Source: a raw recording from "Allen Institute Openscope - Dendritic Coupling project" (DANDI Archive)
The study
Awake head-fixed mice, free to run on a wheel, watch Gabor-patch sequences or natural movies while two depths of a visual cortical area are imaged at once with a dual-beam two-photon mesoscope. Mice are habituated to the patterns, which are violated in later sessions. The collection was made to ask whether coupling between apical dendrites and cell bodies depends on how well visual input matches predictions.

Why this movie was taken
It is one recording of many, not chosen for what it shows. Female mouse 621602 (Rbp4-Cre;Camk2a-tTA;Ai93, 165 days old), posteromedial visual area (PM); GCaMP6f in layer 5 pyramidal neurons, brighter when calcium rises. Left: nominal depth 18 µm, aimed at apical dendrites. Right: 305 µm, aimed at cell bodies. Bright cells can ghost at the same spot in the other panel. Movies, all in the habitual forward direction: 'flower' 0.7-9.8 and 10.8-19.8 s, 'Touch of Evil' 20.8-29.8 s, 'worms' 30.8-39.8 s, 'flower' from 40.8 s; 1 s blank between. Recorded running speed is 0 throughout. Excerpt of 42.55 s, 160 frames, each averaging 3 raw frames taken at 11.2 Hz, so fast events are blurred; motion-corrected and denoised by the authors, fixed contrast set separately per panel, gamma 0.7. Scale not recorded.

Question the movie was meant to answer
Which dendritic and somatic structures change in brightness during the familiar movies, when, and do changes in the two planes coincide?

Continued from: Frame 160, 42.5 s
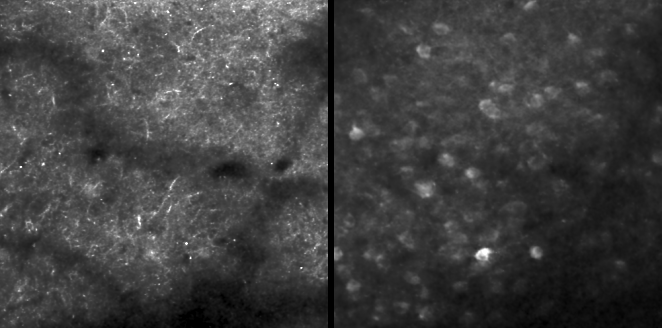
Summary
Layer 5 pyramidal neurons receive mainly bottom-up input near the soma and much long-range feedback in their tufts. In other work, back-propagating spikes and tuft calcium spikes couple these compartments, and V1 tuft events are almost always seen in the soma too, though many somatic events fade before the tuft [PMC6974354]. Here GCaMP6f shows sparse somatic activity passing between small sets of neurons. Somata flare, probably in spike bursts, then clear calcium over roughly one to two seconds. Strong bursts also raise calcium in proximal dendrites (3.5-3.7, 9.6, 15.5 and 35.6 s). Tuft segments brighten briefly, sometimes alongside somata.

Some neurons return at similar times after movie onset. One fires at 2.1, 12.0 and 21.9 s, and two fire about 4 s into every complete movie. 'Touch of Evil' recruits both planes strongly at 21.9 s. 'Worms' brings four intense somata at 34.5 s, then a largely solitary burst at 35.6 s. Few somata flare at 6.4-8.0, 12.8-14.2, 36.4-38.0 and 39.9-41.7 s, before activity restarts in both planes at 42.5 s. Recorded running stays at zero, so running bouts do not explain these changes.

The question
Partly answered. Individual somata, their proximal dendrites, tuft branches and puncta all change. The planes coincide repeatedly, after discounting round superficial patches directly over bright somata as probable ghosts. The best evidence is repetition: one soma with the same tuft branches at 2.1, 12.0 and 21.9 s, a compact soma with the same tuft pair at 5.1 and 26.0 s, and a tiny deep spot with the same tuft segments at 2.1-2.4 and 33.7 s. These are probably parts of single neurons, but no branch is traced and shared input is not excluded. The planes separate when tufts brighten without a clear somatic flare (28.3-28.6 s) or somata flare without a comparable tuft response (8.6, 14.7, 35.6 s), perhaps because the partner lies outside the plane. Frame averaging hides their order. Familiar movies alone cannot test prediction.

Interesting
1. Neighbouring somata activate separately (5.1 versus 8.6 s; the touching pair at 35.1 s). They may receive different inputs or prefer different features. I am confident of the separation, unsure of the cause. Repeated showings with signal extraction that removes neighbour contamination would measure each cell's tuning.

2. Somatic timing repeats across movies more than chance predicts, yet the two flower showings are no more alike than different movies. Two cells flare 3.7-4.5 s into flower (twice), 'Touch of Evil' and 'worms'. Elapsed time since onset, features common to the movies, or arousal could explain this. Confidence is moderate for this excerpt: one from the same mouse a day earlier shows only weak locking, and several events begin in blanks. Many trials, pupil recording and varied movie lengths and onsets would test it.

3. A tiny deep spot flares twice with the same tuft segments (2.1-2.4, 33.7 s), probably an apical trunk cut end-on below its tuft. Confidence is moderate: one of the segments also flares without it at 19.3 s. A fine z-stack, single-cell labelling and imaging with one beam blocked would confirm it; faster imaging could then order tuft, trunk and soma.

